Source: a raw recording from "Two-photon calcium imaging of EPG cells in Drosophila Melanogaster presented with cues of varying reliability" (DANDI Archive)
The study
The authors image EPG neurons, the head-direction (compass) cells of the Drosophila central complex, in head-fixed flies walking on an air-supported ball, with a bright stripe and/or wind as direction cues. They ask how cue reliability shapes the head-direction signal and how cues are combined and learned.

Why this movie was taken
It is one of many recordings across flies and cue conditions, not chosen for what it shows. A bright stripe rotates around an adult female (60D05/GCaMP7f) in open loop, independent of her turns; its speed, direction and position are not in the file. Two-photon imaging of the protocerebral bridge, which runs across the frame; each half maps the full circle of directions. GCaMP7f brightens with calcium. Top: fluorescence, mean of 12 planes. Bottom: rise above each pixel's 20th percentile in the clip; leftover brain movement also shows there. 138 frames, 0 to 29.88 s, about 0.22 s apart, two volumes averaged per frame; rigid in-plane motion correction; no bleaching correction stated; scale not recorded; view possibly mirrored. Ball heading (cumulative degrees, sampled every 1 s to 27 s): between -14 and 41 until 8 s, -61 at 9 s, 136 at 10 s, then 116 to 194.

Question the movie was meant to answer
Where along the bridge is EPG activity, and does its position or strength change while the stripe rotates and the fly turns or stays still?

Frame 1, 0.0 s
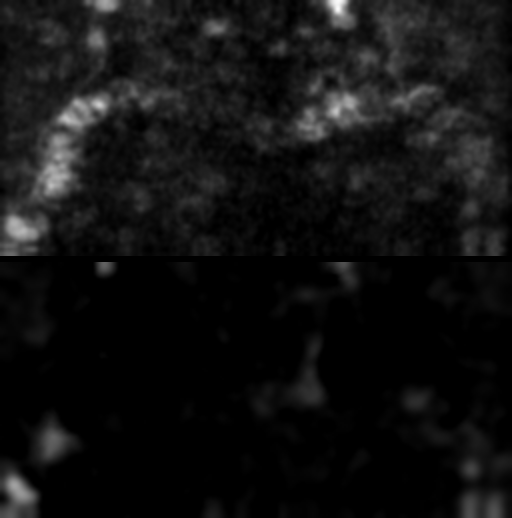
EPG neurons form the fly's compass. Each one takes input in a wedge of the ellipsoid body, outside this view, and sends an axon to a glomerulus in one half of the protocerebral bridge. Work in other flies shows that local excitation and broad inhibition keep a single bump of activity in the ellipsoid body. The bridge carries two copies, one per half, which shift together as heading changes. Self-motion signals push the bump, while visual ring neurons, which inhibit EPG neurons through plastic synapses, anchor it to landmarks. Here the stripe moves regardless of the fly's turns, so the two influences can disagree.

At the start, GCaMP7f fluorescence is uneven along the bridge: strong in the lateral arm of one half, and in the medial part of the other, with the remaining glomeruli dimmer. A lateral-medial pairing is what one heading would produce, because the map runs in the same direction across both halves. The rise above baseline agrees but is modest, strongest far down the bright arm and weaker near the midline of the opposite half. Raw brightness also reflects how much indicator each glomerulus holds, so the pairing is provisional. The bright spots above the bridge are probably somata or neurites, and the signal at the lower corners may be residual motion at the image edge.

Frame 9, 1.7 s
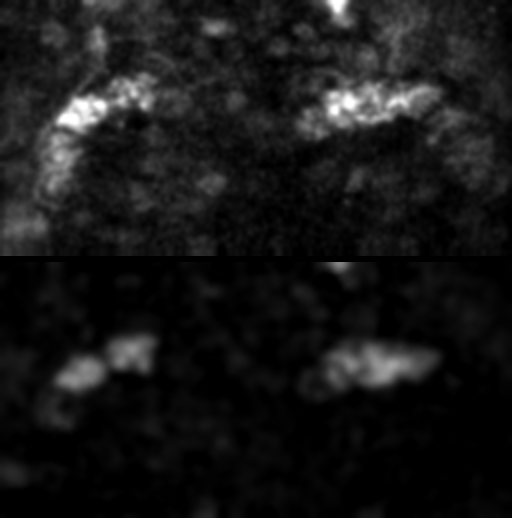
The EPG bump has jumped along the bridge, and its two copies moved together. For about the first second it held still, with calcium rising at the far end of one lateral arm and near the midline of the opposite half. Between about 1.1 and 1.5 s those sites dimmed. Activity rose instead nearer the midline in the first half and further from it in the second, strengthening through 1.7 s. A matched shift in the same direction along the bridge is what one moving heading estimate should produce, so it firms up the provisional pairing.

The move spans roughly two glomeruli, perhaps 90°, if each covers about 45°. Ball heading samples stay within a 55° range until 8 s, so turning alone may not explain it; the rotating stripe probably contributed, but its position is unknown. Local excitation probably recruited the new columns while broad inhibition silenced the old ones. The faint signal left in the lateral arm may be slow calcium or indicator decay.

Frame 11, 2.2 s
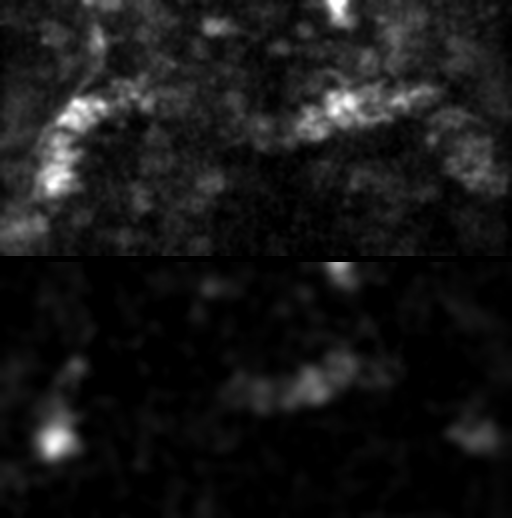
The EPG bump has snapped back to about where it began, reversing the earlier jump. At 2.0 s the old columns still dominated but were fading, with calcium starting to rise down the first half's lateral arm. By 2.2 s the strongest rise was at that arm's far end, while activity in the opposite half moved toward the midline, so both copies again shifted the same way along the bridge. The move spans roughly two glomeruli, mostly within about 0.25 s.

A weaker patch also appeared at the opposite half's lateral end. Since each half maps a full circle, this may be the bump's edge wrapping around from the midline.

The reversal shows that the bump is not simply circling with a steadily rotating stripe, but it does not exclude the stripe as the cause. In recordings of other flies under this protocol the bump cycles about every 1.9 s, so a fast stripe could pull it out and back within one revolution. A brief turn and return is also possible; heading sampled once per second cannot decide. The two halves differ in strength, perhaps through indicator or depth.

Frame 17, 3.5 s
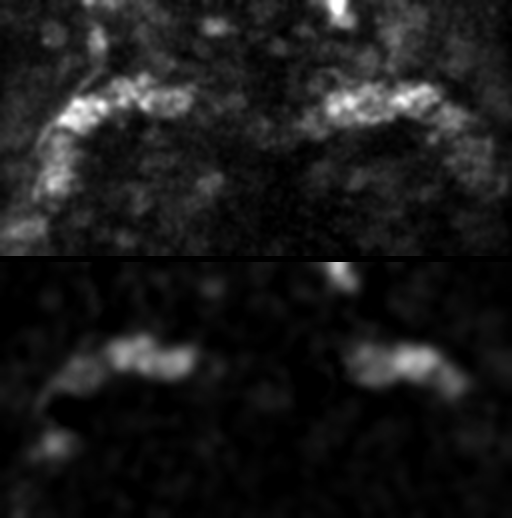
The EPG bump has left its old heading again, and both copies have moved in the same direction along the bridge as in the first jump, but further. Until about 2.8 s it stayed put, with calcium peaking at the far end of the first half's lateral arm. Weak activity then appeared further up that arm. By 3.3 s the old peak was fading as both copies spread through intermediate glomeruli. By 3.5 s activity was shared between two neighbouring glomeruli just medial to the bend of the first half's arm, and was strongest in the outer part of the second half, roughly three glomeruli away, perhaps 135°.

The intermediate stage suggests that neighbouring columns were recruited in turn, though averaging and indicator decay could also blend old and new positions. Ball heading reads 41° at 3 s and 37° at 4 s, so net turning is too small to explain the move and the stripe probably contributed.

The patch at the second half's lateral end faded with the old bump, supporting wraparound. The halves now look similarly strong, so the earlier imbalance probably reflects particular glomeruli rather than a whole half.

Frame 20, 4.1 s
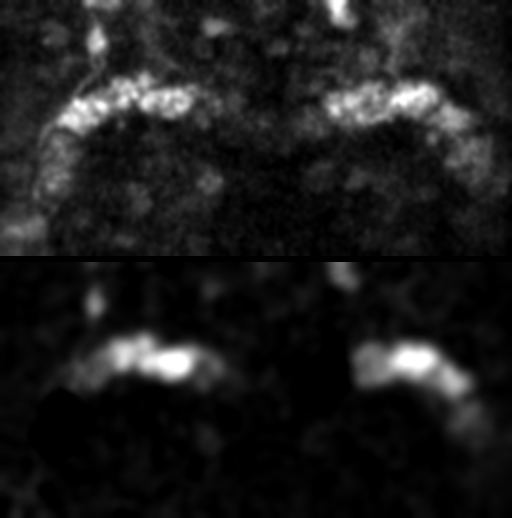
The EPG bump has settled at its new heading, strengthened and crept slightly further in the same direction. The last calcium signal in the first half's lateral arm faded by about 3.9 s with no revival, so it was probably indicator decay rather than a competing bump. In the first half, activity stayed shared between two neighbouring glomeruli until 3.9 s; by 4.1 s the more medial one is slightly stronger, and weak activity reaches the next glomerulus inward. The second half gains activity outward, again a matched shift, but under one glomerulus.

The strengthening came in two steps, between 3.5 and 3.7 s and between 3.9 and 4.1 s, and in both halves. That favours stronger shared drive to these columns, probably from visual or turning input, over a local imaging change. A spot above the first half also brightens; a thin process runs from it toward the bridge, so it may be an EPG soma, though residual motion could contribute.

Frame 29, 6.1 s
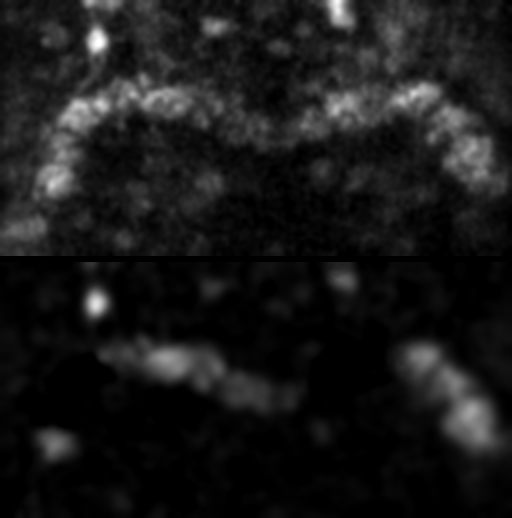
The EPG bump held its heading for about 1.6 s, then began moving on in the same direction, becoming weaker and broader. Until 5.7 s its peaks stayed in the same glomeruli. The second half's outer edge gained calcium at 4.4–4.8 s and then largely receded, a small excursion rather than a move. By 6.1 s calcium had fallen at the old peaks and spread toward the midline in the first half. In the second it was strongest in the lateral arm, roughly two glomeruli outward.

The first half still peaks near its old position, so this is probably a move caught in progress, with old and new columns blended by averaging and indicator decay; weaker drive is also possible. A patch at the first half's lateral end fits wraparound, now on the opposite side from the 2.2 s example.

The putative soma brightened as the bridge peaks fell, so it may belong to another column or report calcium more slowly.

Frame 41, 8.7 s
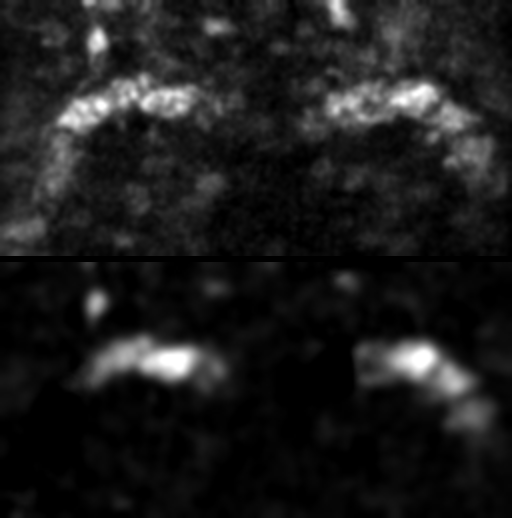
The EPG bump did not complete the move I inferred at 6.1 s: it pushed further, then retreated to its earlier heading and strengthened there. At 6.5 s the columns ahead peaked, with calcium highest at the first half's lateral end and in the second half's lateral arm, while the old columns dimmed without going silent. By 7.0–7.4 s both copies had shifted back together. A dip at 7.9 s, with both lateral sites faintly active again, suggests a second, weaker attempt.

Old and new columns stayed co-active across several frames, longer than averaging alone would explain. Ball heading reads the same at 5, 6 and 7 s, so net turning is unlikely to have moved the bump; the stripe probably pulled it while a weakened network held on to the old heading.

From 8.3 to 8.7 s both peaks brightened sharply in place. Ball heading changes by at least 47° between the 8 and 9 s samples, so movement may be raising drive, as reported in other flies, though the bump has not yet shifted. The putative soma dimmed from 7.9 to 8.3 s and then barely changed as these peaks brightened, again suggesting another column.

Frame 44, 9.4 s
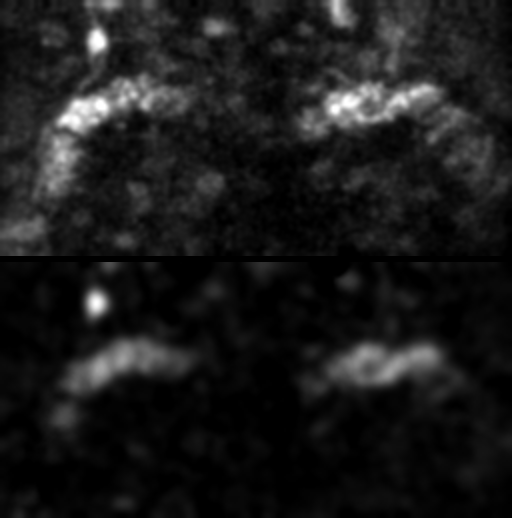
The EPG bump is now travelling the opposite way along the bridge from its main earlier moves, weakening and broadening as it goes. From 8.7 to 9.4 s calcium fell steadily at the old peaks and in the second half's lateral arm. Activity spread outward in the first half and toward the midline in the second, so both copies again shifted together, by roughly one to one and a half glomeruli. By 9.4 s faint leading edges reach the first half's lateral arm and the second half's medial end.

The graded shift suggests that neighbouring columns are recruited in turn. Ball heading reads -61 at 9 s and 136 at 10 s, so turning probably contributes, though the stripe may too and the samples cannot time the turn. The brief 8.7 s brightening did not persist, which weakens my idea that movement simply raises drive; spreading activity across columns could lower the peak.

The putative soma, its process now clearer, brightened as outer columns activated, so it may belong to one of them.

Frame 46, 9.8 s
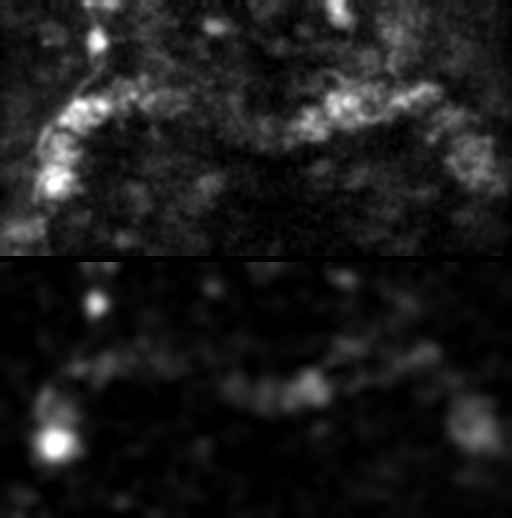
The EPG bump has completed its move and sharpened near the heading it held at 0 and 2.2 s. At 9.6 s it was still broad, with old columns active while calcium spread down the first half's lateral arm and into the second half's medial end. By 9.8 s calcium peaked strongly at that arm's far end and near the second half's midline, while the old columns largely faded. Broad inhibition probably suppressed them as the new columns strengthened.

A patch at the second half's lateral end and faint activity at the first half's medial end fit both copies wrapping around together.

Since 8.7 s the bump has moved roughly three to four glomeruli, perhaps 135–180°. The ball samples differ by 197° between 9 and 10 s, a turn of comparable size, so turning probably contributes, but the stripe may too.

The old columns' rapid fading makes indicator decay alone a weaker explanation for the prolonged co-activity at 6.5–7.4 s. The putative soma's process now appears to follow the lateral arm's outer edge, supporting an outer column.

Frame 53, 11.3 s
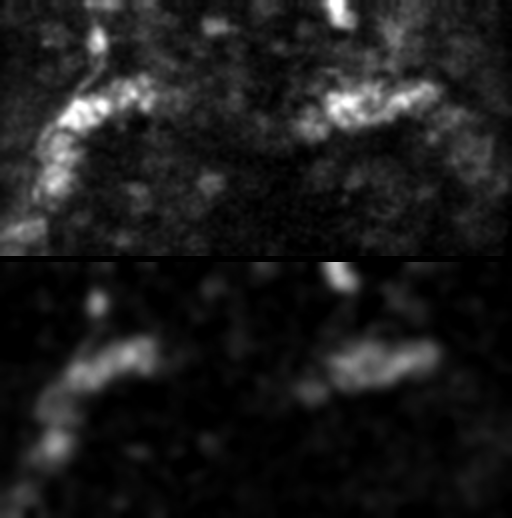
The EPG bump held the heading it reached at 9.8 s, sharpened, then started back in the direction of its main earlier moves. From 10.0 to 10.5 s the old columns sank to baseline while calcium stayed high at the first half's lateral tip and near the second half's midline, as expected if broad inhibition suppresses the rest of the ring. The second half's lateral patch dimmed by 10.5 s, which fits a wrapped trailing edge withdrawing. By 10.9 s intermediate columns were active in both halves, and by 11.3 s they dominated, roughly two glomeruli away, with the peaks now lower and broader. The tip's residual calcium may be a trailing edge or indicator decay.

Ball samples from 10 s span 78°, so turning cannot be excluded; the stripe may contribute.

The putative soma dimmed while the tip stayed strongly active, so my outer-column assignment looks doubtful. A spot above the second half brightened from 10.0 s and outlasted the departure, perhaps reporting calcium slowly in a soma or neurite.

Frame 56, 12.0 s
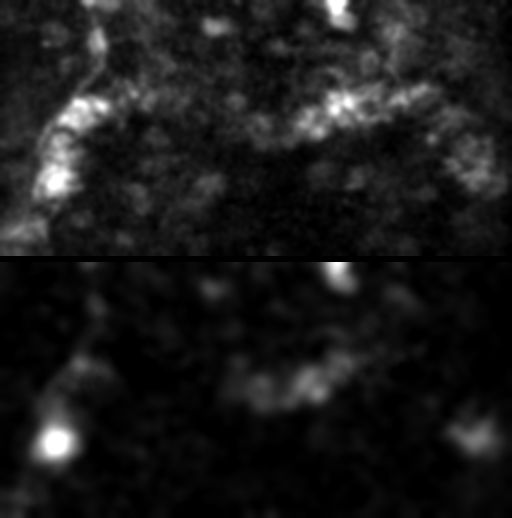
The EPG bump has abandoned its new move and snapped back to the heading it held at 9.8 s, much as it did at 2.2 s. At 11.6 s calcium still favoured the intermediate columns, spreading slightly toward the midline in the first half. By 11.8 s those columns had dimmed, the first half's lateral tip had brightened sharply and the second half's activity had shifted toward the midline. By 12.0 s the tip dominated and the second half's lateral end had lit up again, consistent with wraparound.

The tip strengthened where it had stayed weakly active, with no clear peak crossing the columns between, so my 11.3 s suggestion of indicator decay alone now looks unlikely. Probably the old heading persisted at low strength and won when drive shifted, with inhibition silencing its rival. A sweep faster than the frame interval remains possible, as does a brief turn or stripe input.

The putative soma dimmed with the intermediate columns, perhaps its own.

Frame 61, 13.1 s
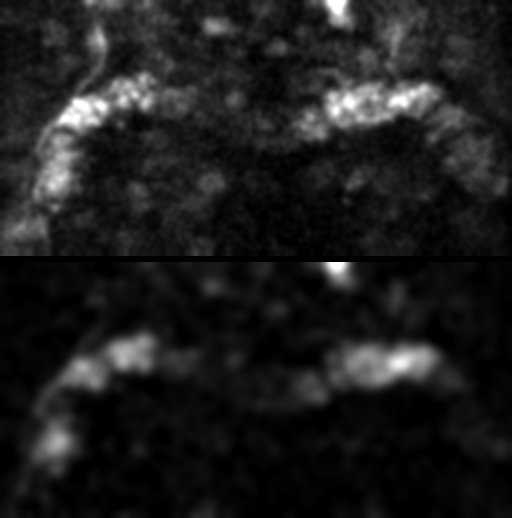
The EPG bump has reached roughly the heading it held at 1.7 and 11.3 s, apparently by going the long way around the compass. At 12.2-12.4 s calcium stayed high at the first half's lateral tip and near the second half's midline, while the second half's lateral end strengthened and faint activity entered the first half's medial end. By 12.6 s activity was creeping inward from that lateral end and outward from the first half's medial end, while columns just outside the second half's midline peak stayed quiet. This favours wraparound over a reversal. From 12.9 to 13.1 s the intermediate columns strengthened in both halves as the old sites faded.

The long route spans perhaps five glomeruli, about 225°, in under a second; the direct one would be about two to three. Ball heading reads 161° at 12 s and 176° at 13 s, which makes stripe input a likely contributor, though brief turns go unsampled. The tip's persistence also allows two competing headings.

The putative soma did not brighten with these columns, weakening my 12.0 s assignment.

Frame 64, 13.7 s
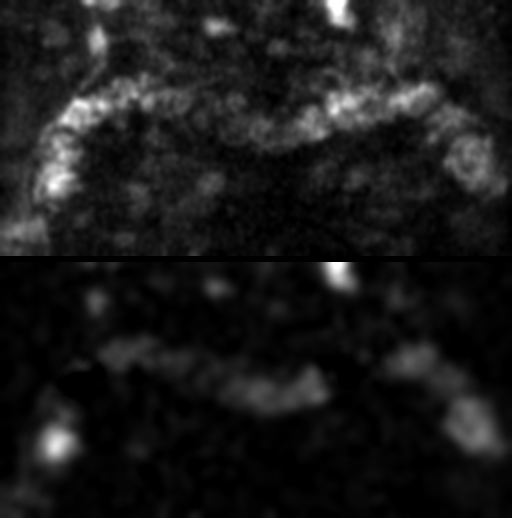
The EPG bump held its heading until 13.3 s, with the first half's lateral tip still fading, then weakened and broke toward the one it had at 12.4 s. By 13.5 s calcium was falling at both peaks, and weak activity had appeared at the second half's lateral end. By 13.7 s the tip was strongest, with broader activity near the midline and at that lateral end.

The old columns emptied unevenly. Those further out in the first half and nearer the midline in the second fell to baseline, while their neighbours on the opposite side kept some calcium. Both copies therefore probably moved in the main earlier direction, wrapping around and retracing the route inferred at 13.1 s. The tip's revival where calcium had lingered also fits a competing heading regaining strength. The wide, low activity suggests inhibition had not yet selected one heading, though averaging could blend the two. Stripe and turning contributions remain unresolved.

The putative soma brightened during this spread, as at 6.1 and 9.4 s, so its column remains uncertain.

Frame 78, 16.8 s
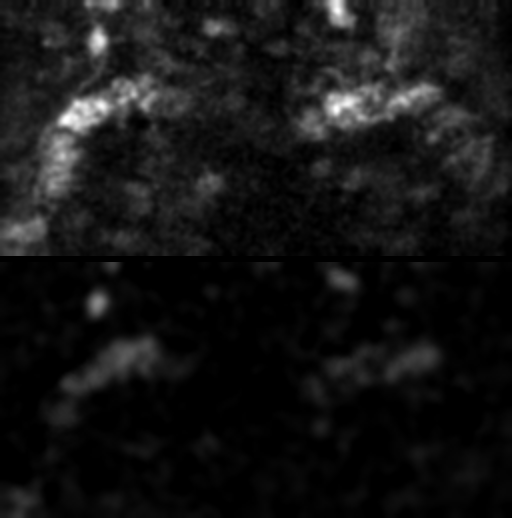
The EPG bump is swinging back and forth between two headings about two glomeruli, perhaps 90°, apart, and the swings are regular. By 14.2 s the wrapped activity near the first half's midline and at the second half's lateral end had largely faded, leaving the first half's lateral tip co-active with intermediate columns. The tip then dimmed, and by 15.3 s the intermediate columns dominated both halves. By 15.7 s they had fallen to baseline and a narrow bump was back at the tip and near the second half's midline. It was there again at 16.4 s, but by 16.8 s the intermediate columns had replaced it.

Both copies switched together, so one network is being pushed between headings. Ball heading reads 164–165° at every sample from 14 to 17 s, so the fly was probably not turning. Since 10.5 s the tip has come back about every 1.8 s, close to the 1.9 s cycle of the bump in other flies under this protocol, so the rotating stripe is probably pulling the bump once per revolution without carrying it all the way round. Activity is weak while the ball heading stays constant, which fits reports that the EPG bump grows with turning speed (PMC9729112); the tip's revival argues against bleaching alone.

These swings, without activity around the far side, weaken my wraparound route at 13.1 s. The spot above the second half faded from 14.0 s, consistent with slow somatic calcium decay.

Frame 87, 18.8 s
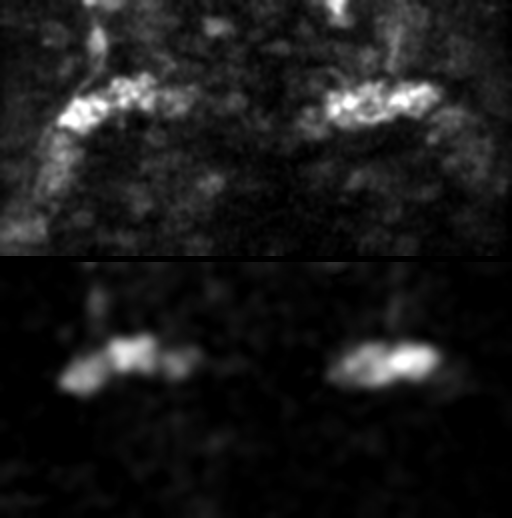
The EPG network swung between its two headings once more, and the intermediate one is now strongly active. By 17.4 s the intermediate columns in both halves had fallen to baseline, leaving calcium at the first half's lateral tip and near the second half's midline, where it remained at 17.9 s. This tip visit again follows the last by a little under 2 s. By 18.1 s the intermediate columns were broadly active alongside that old bump, which faded by 18.3 s and was gone at 18.8 s. Meanwhile both copies strengthened and their weight shifted in the main earlier direction by about one glomerulus: inward in the first half, outward in the second.

Local excitation probably reinforced the winning columns while inhibition silenced the rival. Ball heading was constant from 14 to 17 s but reads 137° at 18 s and 163° at 19 s, so renewed turning may have raised the drive, with the stripe setting when the bump moved. This heading can clearly support strong activity, so its weakness at 16.8 s was a passing state.

The putative soma dimmed before 17.9 s, then lengthened but did not brighten as these columns peaked, again arguing against them as its partners, though a focus shift could contribute.

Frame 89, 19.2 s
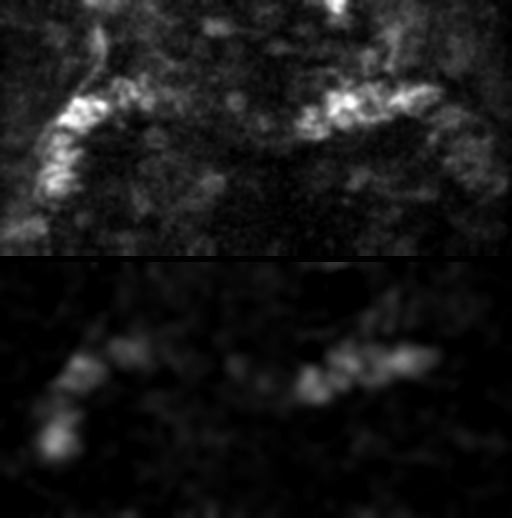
The EPG network is already giving up the heading that was so active at 18.8 s. By 19.0 s calcium was falling across the intermediate columns of both halves, and in the first half the most medial edge faded most. Weak activity had appeared just down the first half's lateral arm and at the second half's medial end. By 19.2 s the first half's lateral tip was its strongest site and the second half's medial end had brightened, while the old columns stayed active at lower strength. Both copies are therefore shifting together, opposite to the main earlier direction.

The loss of the far edge and the early signal in the upper arm suggest recruitment of neighbouring columns, more like a travelling bump than the earlier swaps. However, calcium now dips between tip and old columns, so two competing headings remain possible, as does blending by indicator decay. High activity evidently does not lock the heading in place. The shift keeps the earlier rhythm of tip visits, so the stripe probably dislodged the bump; the fly also turned, since ball heading reads 163° at 19 s and 194° at 20 s.

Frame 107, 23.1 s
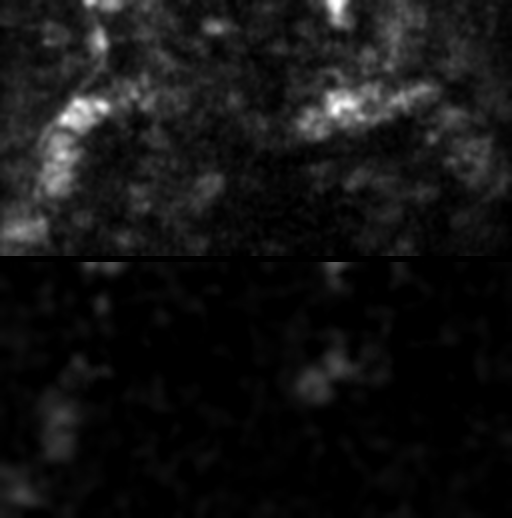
The EPG bump first completed its return to the first half's lateral tip, then swung partly away and back, and finally lost most of its strength. By 19.6 s the tip and the second half's medial end dominated, so the tip heading won the contest seen at 19.2 s. Calcium then fell in both halves while activity spread inward in the first half and outward in the second, a matched shift of about one glomerulus by 20.7 s. By 21.4 s the bump had returned to the tip and partly recovered. At 21.8–22.9 s it spread the same way again while the tip faded. The two tip visits are again a little under 2 s apart, now as a smaller swing.

By 23.1 s both copies are barely above baseline, with remnants mainly in the lateral arm and near the second half's midline. This rapid fall, after the earlier recovery, fits weaker shared drive better than bleaching. Ball heading stays at 177–178° from 22 s, so the fly had probably stopped turning, and in other flies bump amplitude rises with rotational speed (PMC9729112). The putative soma and other spots above the bridge brightened slightly, but the surrounding tissue keeps its pattern, which argues against a large focus shift.

The spot above the second half brightened with the tip at 19.6 s, as at 10.0 s, so it may belong to that heading's columns.

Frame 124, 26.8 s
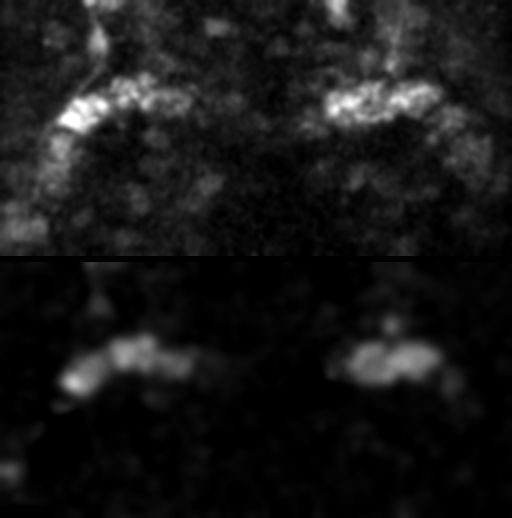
The EPG network has come out of a weak spell lasting about three seconds and rebuilt a strong bump at the intermediate heading. The heading signal stayed unsettled while weak. At 23.6–23.8 s calcium briefly rose at the first half's lateral tip and near the second half's midline, but by 24.4 s both copies had moved to the intermediate columns, which flared at 24.6 s. They then swung partly back by 25.1 s and nearly vanished at 25.3–26.0 s. Recovery began at about 26.2 s in the upper part of the first half's arm, and by 26.8 s both copies were bright and had moved about one glomerulus in the main earlier direction.

Shared drive to the network probably fell and then returned; sustained bleaching or damage cannot explain the recovery. Ball heading stays at 177–178° from 22 to 26 s and reads 160° at 27 s, so the weak spell coincides with a pause in turning and the recovery with its end. The bump's movement during that pause was probably driven by the stripe, with low recurrent excitation leaving its position easily shifted.

The recovered bump spans about three glomeruli in the first half but only about two in the second, much as the strong tip state did there at 9.8–10.3 s, so it is not clearly broader; the tip looks narrow in the first half partly because the arm ends there. The putative soma brightened only slightly, so its column remains unresolved.

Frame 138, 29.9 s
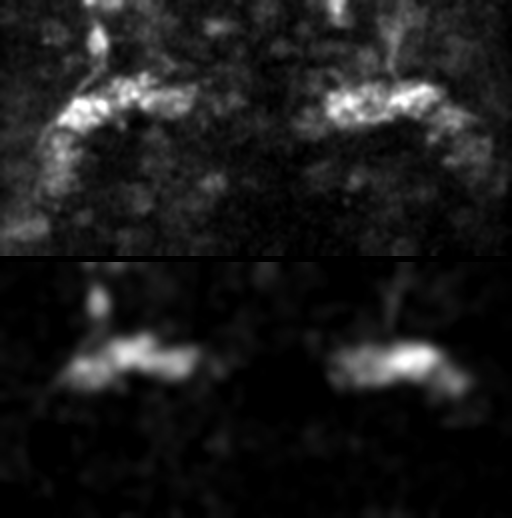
The EPG bump held the intermediate heading and strengthened, then withstood a brief challenge from the tip heading. By 27.9 s calcium had risen in both halves, with its weight shifting inward in the first half and outward in the second, a matched shift of under one glomerulus. At 28.8–29.0 s those columns dimmed while the first half's lateral tip and the second half's medial end lit up together, joined at 29.0 s by the second half's lateral arm. By 29.2–29.4 s the intermediate columns had recovered and the tip was silent, a state that lasts to the end.

The old columns never fell silent, so recurrent excitation probably kept them ready to rebound and inhibition then suppressed the rival. The challenge falls close to where the earlier rhythm of tip visits, about 1.9 s apart, would place one, so the stripe probably tipped the balance briefly. The visit due near 27.2 s is missing, so a strong bump can resist this pull. Ball samples stop at 27 s and stripe position is unavailable, so this stays an inference.

The bump is still about three glomeruli wide in the first half and about two in the second, so its width gives little evidence of incomplete sharpening. The putative soma brightened most at the end, lagging these columns, though a small focus shift could contribute.

